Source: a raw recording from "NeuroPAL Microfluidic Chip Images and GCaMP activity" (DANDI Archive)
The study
The authors image the heads of young adult C. elegans of a NeuroPAL strain (here OH16230), whose colour code identifies each neuron in a separate still image, to ask how activity across identified neurons represents chemical stimuli.

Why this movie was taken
The worm, semi-immobilized in a microfluidic chip, got 10 s pulses of 2,3-pentanedione (odour, 19.8 to 29.8 s), 2-butanone (odour, 79.8 to 89.8 s) and 160 mM NaCl (salt, 139.8 to 149.8 s). The single grey panel shows GCaMP6s in the nuclei of all neurons (round spots, brighter when calcium rises). Spinning-disk volumes at 4 per second were averaged in threes, about 0.75 s per frame; the clip is an excerpt running 0 to 179.2 s. Each frame is a maximum projection of 21 planes 1.5 µm apart, so nuclei can overlap. Pixels are 0.267 µm. Contrast is fixed (gamma 0.7); motion and bleaching are uncorrected. Fine specks behind the brain are probably autofluorescent gut granules. No neuron is labelled, and the view may be rotated or mirrored.

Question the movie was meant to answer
Does the brightness of any head nuclei change around each chemical pulse, and if so which, when and in what direction?

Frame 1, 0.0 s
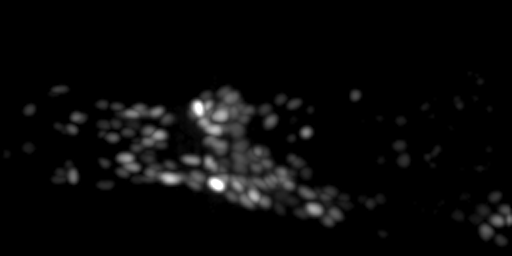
The brain of a young adult *C. elegans* is at baseline here, about 20 s before the first odour. Its nuclei form recognisable groups. An anterior group lies toward the nose, and a gap behind it is probably the nerve ring, the neuropil where head neurons synapse, unseen because GCaMP6s is confined to nuclei. Behind the gap lie two crowded groups. I call one the dorsal or lateral group and the other, which tapers back probably into the retrovesicular ganglion, the ventral group. If the head is rotated, the two may be left and right lateral ganglia seen obliquely. The isolated cluster far behind could be another part of the body.

Amphid sensory neurons send dendrites to the nose and axons into the ring, where interneurons and motor neurons turn chemical cues into steering and reversals. In other work, AWA is activated by odours, AWC falls silent in odour and fires on its removal, and ASE neurons sense salt (PMC8045692). The pulses ask which nuclei gain or lose calcium, and whether at onset or offset.

Two nuclei already saturate, one at the front of the dorsal or lateral group and one in the ventral row, while most glow dimly to moderately. They may hold high calcium or simply more reporter; one frame cannot tell. Saturation would also hide further rises in them. No stimulus has arrived, so any fluctuation before 19.8 s is spontaneous.

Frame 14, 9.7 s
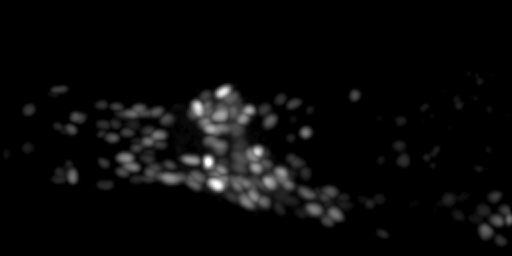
The brain is switching its internal activity state on its own, about 10 s before any odour arrives. Two nuclei lead. One just behind the nerve-ring gap, near the ventral ganglion, brightens from about 1.5 s to saturation by about 6.7 s, and one at the outer edge of the dorsal or lateral group climbs steadily from about 3 s. A more posterior lateral nucleus follows, and between 8.2 and 9.7 s several dorsal, lateral and ventral nuclei rise nearly together.

Others fall at that step: the front dorsal or lateral nucleus leaves saturation, and ventral nuclei on both sides of the ring dim. Because the nuclei hold position and change in opposite directions, this is neither movement nor bleaching. The front nucleus's earlier glare was therefore at least partly calcium.

In other immobilized worms, opposed groups of interneurons and motor neurons alternate spontaneously between forward and reversal commands. This is probably such a transition, though its direction cannot be read without identities.

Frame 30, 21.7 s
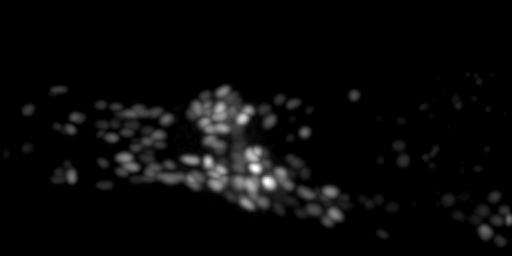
The brain finishes its spontaneous switch and holds the new state, and then several neurons change together within about 2 s of the 2,3-pentanedione reaching the worm. From 9.7 to 13.5 s, neurons behind the ring recruited at the switch climb together: a dorsal or lateral pair, a trio nearer the ventral ganglion and a ventral nucleus that saturates. Most then begin to ebb from about 15 s. The early leaders, just behind the gap and at the outer edge, decay instead, so they probably belong to a different functional group. Such sustained co-activation fits a motor command state, forward or reversal.

Between 19.5 and 21.7 s, one nucleus inside the dorsal or lateral group and one in the ventral group more than double in brightness, and a neighbour of the ventral one brightens by about 40%. If the head is rotated, the first two could be left and right partners, such as the odour-activated AWA pair. An inner nucleus at the rear of the dorsal or lateral group does the opposite, losing about 30%, as expected of an odour-inhibited cell such as AWC. The outer-edge leader and two plateau neurons also drop steeply, though they were already ebbing. These are the first candidates for odour-onset responses, and one coincidence cannot exclude spontaneous activity.

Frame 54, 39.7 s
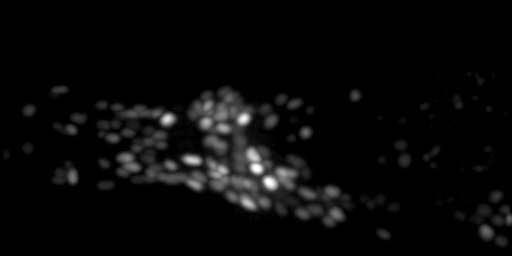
The odour responses last as long as the odour, and the brain keeps its command state throughout. The two bright candidates stay high until about 29 s, begin falling with removal at 29.8 s and are close to baseline by 39.7 s. The smaller ventral neighbour is back down by 25 s. The set therefore contains sustained ON responses and one brief one. The rear inner nucleus stays dark through the pulse and for the 10 s after it, so this possibly odour-inhibited cell shows no prompt OFF rebound.

The plateau neurons dip to about 24 s and most recover by 28 to 30 s, together with a front dorsal or lateral nucleus, while one of the dorsal or lateral pair and one of the trio fade out for good. The opening leaders stay dim. The state is thus reshaped around the odour rather than replaced. As the gap nucleus and its outer-edge partner finish decaying, three nuclei along the ventral edge and farther back light up, possibly an opposing group.

Two nuclei flanking the nerve-ring gap then climb slowly to high levels by 39.7 s. The front one is already ramping before removal, so this is not a clean offset response. RME motor neurons, linked to forward movement in other work (PMC13661047), are one possibility.

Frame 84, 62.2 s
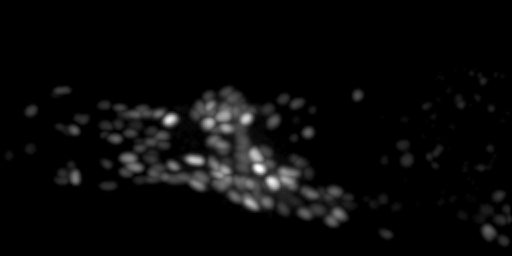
With no chemical present, the brain passes through a brief, reversible internal episode. By 43.5 s a nucleus just posterior to the brightest ventral one and a dimmer nucleus along the ventral edge lose calcium. As they stay low, a nucleus just behind the nerve-ring gap and one at the outer edge of the dorsal or lateral group rise by about 47 s, peak near 51 s and fall by 58.5 s, when the suppressed pair starts to recover.

The two risers sit where the leaders of the first spontaneous switch were. If they are the same cells, they form a recurring functional pair. This time the broad plateau set does not follow, and the neurons flanking the gap stay raised, the rear one dimming slightly. The command state therefore probably persists, with a smaller circuit alternating inside it, perhaps head-bending motor neurons such as SMD. Beginning about 14 s after odour removal, the episode is unlikely to be a direct sensory offset response.

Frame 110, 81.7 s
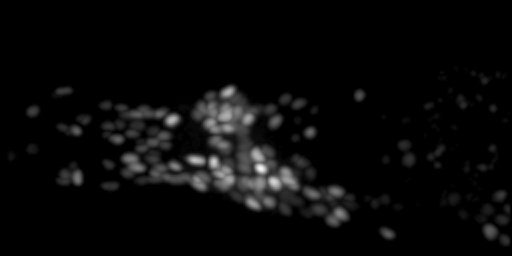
The small circuit inside the brain swings again before the second odour, and a distinct set of neurons then responds as 2-butanone arrives. By 69 s the ventral-edge nucleus has dimmed, and the one behind the brightest ventral pair is fading too. The recurring pair then rises: the nucleus just behind the nerve-ring gap from about 70 s, levelling off by about 76 s, and its outer dorsal or lateral partner less steadily, still climbing at 81.7 s. Suppression again comes 2 to 3 s before activation, which strengthens the case for a reciprocal circuit, probably in head motor control. It starts before 79.8 s, so butanone did not cause it. The two nuclei flanking the gap dim from peaks near 66 and 70 s.

Between 79.5 and 81.7 s, the ventral nucleus that brightened with pentanedione doubles again, and its dorsal or lateral counterpart rises weakly, as a shared ON response would. The rear inner nucleus had slowly regained its signal from about 60 s and now loses about a third of it, repeating its pentanedione behaviour. A posterior ventral nucleus dims with it, a more anterior ventral one brightens, and a faint nucleus far toward the nose begins to rise, which it did not do for pentanedione. Recurrence at a second pulse makes these changes more likely to be chemosensory.

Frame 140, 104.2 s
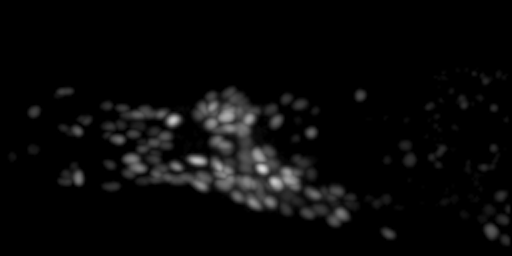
The head circuit swings back during the butanone pulse, and two odour-offset responses follow. The recurring pair, just behind the nerve-ring gap and at the outer dorsal or lateral edge, stays high to 85.5 s and collapses by about 89 s, before removal, as its three ventral opponents return. A front dorsal or lateral nucleus peaks near 93 s, then fades. It also rose late in the first odour, so odour may hasten this swing, but spontaneous cycling explains it as well.

The ventral ON nucleus weakens but stays raised, with a second smaller peak near 87 s, and is back to baseline by about 94 s: an adapting response that ends with the odour. A faint nucleus far toward the nose also stays up until removal. The rear inner nucleus is dark throughout, then doubles between about 91 and 95 s and keeps climbing to about 103 s. Silence in odour and activation on removal is the AWC pattern in other work (PMC8045692), although this cell did not rebound promptly after pentanedione. A ventral nucleus near the ON cell rises from about 91 s, doubles by 96 s and then wanes, perhaps a downstream interneuron. Both gap-flanking neurons recover partly after removal, so the command state still persists.

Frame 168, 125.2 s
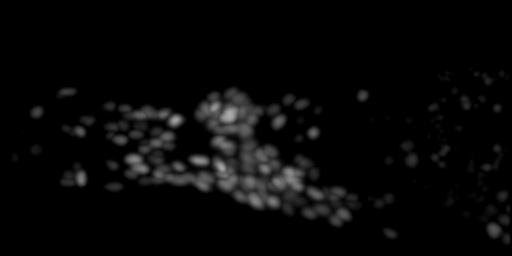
The head circuit cycles again with no chemical present, while the longer-lasting command state begins to run down. The nucleus just behind the nerve-ring gap gains calcium from about 105 s, stays high from about 110 to 115 s and falls by 118.5 s. A nucleus on the inner margin of the dorsal or lateral group rises with it, and one in the ventral group brightens briefly. Against them, the three ventral-edge and posterior ventral nuclei drop at about 104 s, return by 118 to 119 s and stay up to about 125 s. This third antiphase swing, about 34 s after the last and so no faster, again has suppression leading. It strengthens the reciprocal-circuit reading, perhaps mutual inhibition between head-bending motor neurons. The outer-edge partner is barely involved, so that pairing is looser than I suggested.

The plateau neurons, two bright ventral nuclei and one at the rear of the dorsal or lateral group among them, lose about half their signal between 101 and 116 s, recover briefly near 121 s and fall again by 125.2 s. The gap-flanking neurons fade on a similar course. Quiet nuclei hold steady, so bleaching cannot explain this. Salt will meet a brain whose state is already unstable, so a single coincident rise will be weak evidence.

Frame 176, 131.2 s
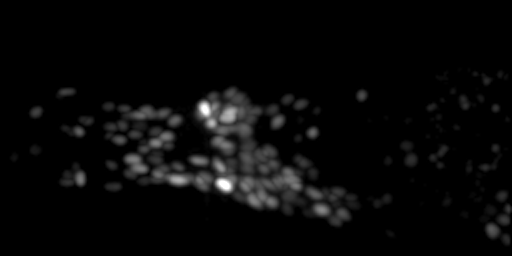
The brain makes an abrupt, spontaneous change of command state more than 8 s before the salt. The old state goes first: the plateau neurons, falling since about 121 s, are nearly at baseline by 127.5 s, and the nuclei flanking the nerve-ring gap and the ventral-edge group collapse over the same seconds. An isolated nucleus behind the ventral ganglion also goes dark. Two new leaders then rise together, one at the front edge of the dorsal or lateral group and one in the ventral group behind the ring. Both are dim at 126.0 s, clearly raised by 127.5 s and saturated by 130.5 s. A smaller neighbour of the front nucleus, a ventral nucleus ahead of the ring and a posterior ventral nucleus follow more weakly. The nucleus just behind the gap stays low, so the head-bending circuit does not drive this.

This pattern resembles the opening state, when front and ventral nuclei saturated until the first switch, so the brain is probably returning to it. The tight synchrony suggests coupled partners or shared input, as in a left-right pair of command interneurons. In other work, reversal-linked AVA and forward-linked RME neurons are anticorrelated (PMC13661047). If the flanking cells are RME, the leaders probably belong to the reversal side. Since no chemical is present, this is the new baseline for judging salt.

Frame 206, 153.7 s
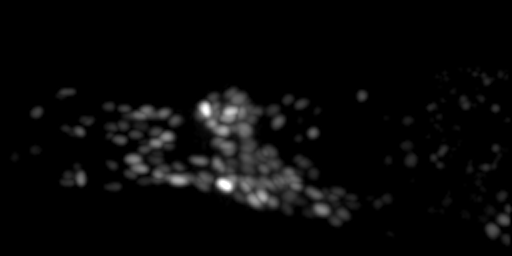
The brain gives its strongest stimulus-linked response yet. One nucleus inside the dorsal or lateral group is dim until the salt arrives, more than triples by 142.5 s, declines gently through the pulse and falls steeply from 149.8 s, being most of the way to baseline by 153.7 s. It barely responded to either odour, and no mirrored partner joins it, which suits ASEL, the left-sided neuron activated by rising salt in other work (PMC8045692). It remains unidentified and seen in one trial.

The rear inner nucleus does the reverse: it loses about half its signal by 142.5 s, stays low through 150.0 s and rebounds well above its earlier level by 153.7 s. It also darkened in both odours and rebounded after butanone, so it is not specific to salt. That argues for a broadly inhibited cell, perhaps AWC-like, over ASER. A posterior ventral nucleus and an outer dorsal or lateral one follow the same course more weakly. The faint nucleus far toward the nose, which rose with butanone, rises again for the salt pulse.

The front and ventral leaders hold their state, so salt evokes no obvious global switch, although saturation could hide further rises. A nucleus behind the front leader was already brightening by 138.7 s, through ongoing network dynamics.

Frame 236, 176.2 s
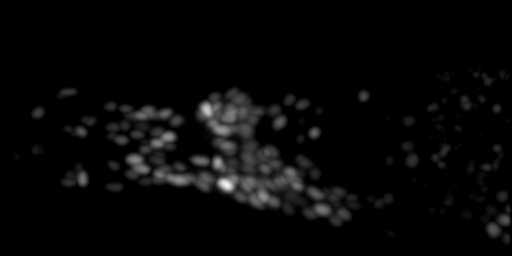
The brain lets its salt responses expire while its spontaneous motor state slowly runs down. The rear inner nucleus, dark during salt and bright after it, stays high to about 158 s and then declines through 165 s to near its opening level. A pentanedione-responsive nucleus in the same group brightens modestly after salt removal and drops by about 161 s, but overlap with a fading neighbour makes its response uncertain.

A small nucleus beside the saturated ventral leader doubles by about 159 s, and one just behind it rises more modestly; both start 2 to 4 s after salt removal and wane by about 169 s. The one behind also rose after butanone removal, so it is probably an OFF response repeated across stimuli, perhaps in an interneuron downstream of the inhibited sensory cells. The one beside the leader did not repeat in that way.

The front dorsal or lateral leader sinks steadily from saturation, and its ventral partner dims less. Most neighbours hold, so bleaching alone is unlikely. As they decay, the nucleus just behind the nerve-ring gap makes small pulses near 155 and 163 s and a larger rise by 172.5 s, echoing the first switch. The brain may therefore be nearing another spontaneous transition, with no chemical present.

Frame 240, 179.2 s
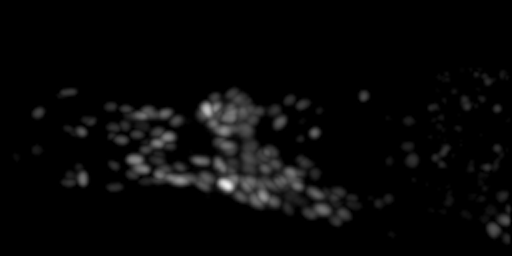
The brain's small head circuit swings back without tipping the wider network into a new state, about 30 s after salt removal. The nucleus just behind the nerve-ring gap loses calcium from 176.2 to 179.2 s, and one on the inner margin of the dorsal or lateral group dims more modestly alongside it. The ventral-edge and posterior ventral nuclei that opposed it earlier rise in the same seconds, for the first time since the leaders returned. The antiphase relation therefore survives the change of command state, which strengthens the case for a reciprocal circuit, perhaps among head motor neurons.

The ventral leader stays bright and the front leader remains raised, while a small neighbour of the front leader brightens slightly. My suggestion that a spontaneous transition was near is therefore not borne out within this recording; the gap nucleus can cycle while the command state persists.

Across the movie, the salt ON cell is the strongest stimulus-linked response. The cell inhibited by all three chemicals and the nuclei activated by both odours are the most repeatable. Each chemical came once, so single-trial doubts remain for any one of them.

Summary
Head sensory neurons feed the nerve ring, where interneurons and motor neurons sustain command states; nuclear GCaMP6s reports their calcium. This brain mostly generated its own activity. It began with a front dorsal or lateral nucleus and a ventral one saturated, then switched near 10 s, before any stimulus. A different set then held a plateau for nearly two minutes, joined from about 28 s by two neurons flanking the nerve-ring gap. The first odour coincided with a dip in that plateau, not its end. It ran down from about 101 s and collapsed by 127 s, just before the opening pattern returned with no chemical present. That pattern was waning at 179.2 s.

Within the long state, a smaller circuit led by the nucleus just behind the gap rose near 45, 72 and 106 s, each time 1 to 3 s after three ventral opponents fell. The long state is probably forward and the leaders' state reversal, because the flanking cells behave like RME and oppose the leaders, but no neuron is identified. Quiet nuclei kept their brightness, so bleaching explains little.

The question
Yes, several nuclei change at the pulses.

Salt: one dorsal or lateral nucleus more than triples within 3 s, stays raised and falls at removal, with little response to odours. It resembles ASEL.

Both odours: a ventral nucleus brightens within 2 s (about 2.5-fold for pentanedione, 2-fold for butanone) and falls at removal. A dorsal or lateral counterpart does so strongly for pentanedione and weakly for butanone. They resemble AWA.

All three: an inner nucleus at the rear of the dorsal or lateral group loses 30 to 50% in each pulse. It rebounds within seconds after butanone and salt, but only from about 60 s after pentanedione. It is AWC-like rather than a salt-specific ASER. A posterior ventral and an outer dorsal or lateral nucleus dim more weakly.

Others: a faint nucleus far toward the nose rises with butanone and salt but not pentanedione. One ventral nucleus rises after butanone and after salt removal. Two other animals given the same chemicals also have a cell activated by both odours and cells inhibited by all three. Each chemical came once here, nuclei overlap and none is identified.

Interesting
1. The inhibited cell recovers slowly after pentanedione but quickly after butanone and salt. In the two other animals, one inhibited cell likewise stayed low longer after pentanedione than after butanone. The odour may clear slowly, or leave a lasting adaptation. Fairly sure of the difference, unsure of its cause. Test: identify the cell by NeuroPAL, vary dose and order, and track delivery with dye.

2. The brain revisits a specific state. The front, ventral and posterior ventral nuclei of 0.0 s return together at 127 to 131 s as the plateau cells and gap flankers go dark. An isolated nucleus behind the ventral ganglion, possibly a ventral cord motor neuron, builds through the long state, flares near 46 and 70 s and goes dark at the switch. Sure of the recurrence, less of its direction. Test: identify the cells and compare with AVA, AVB and RME.

3. A slow head circuit alternates within the long state, with suppression of the ventral opponents preceding activation of the gap nucleus. It may be SMDD against SMDV, nested inside a locomotor command. Moderately sure. Test: cross-correlate identified traces, then inhibit one side optogenetically.

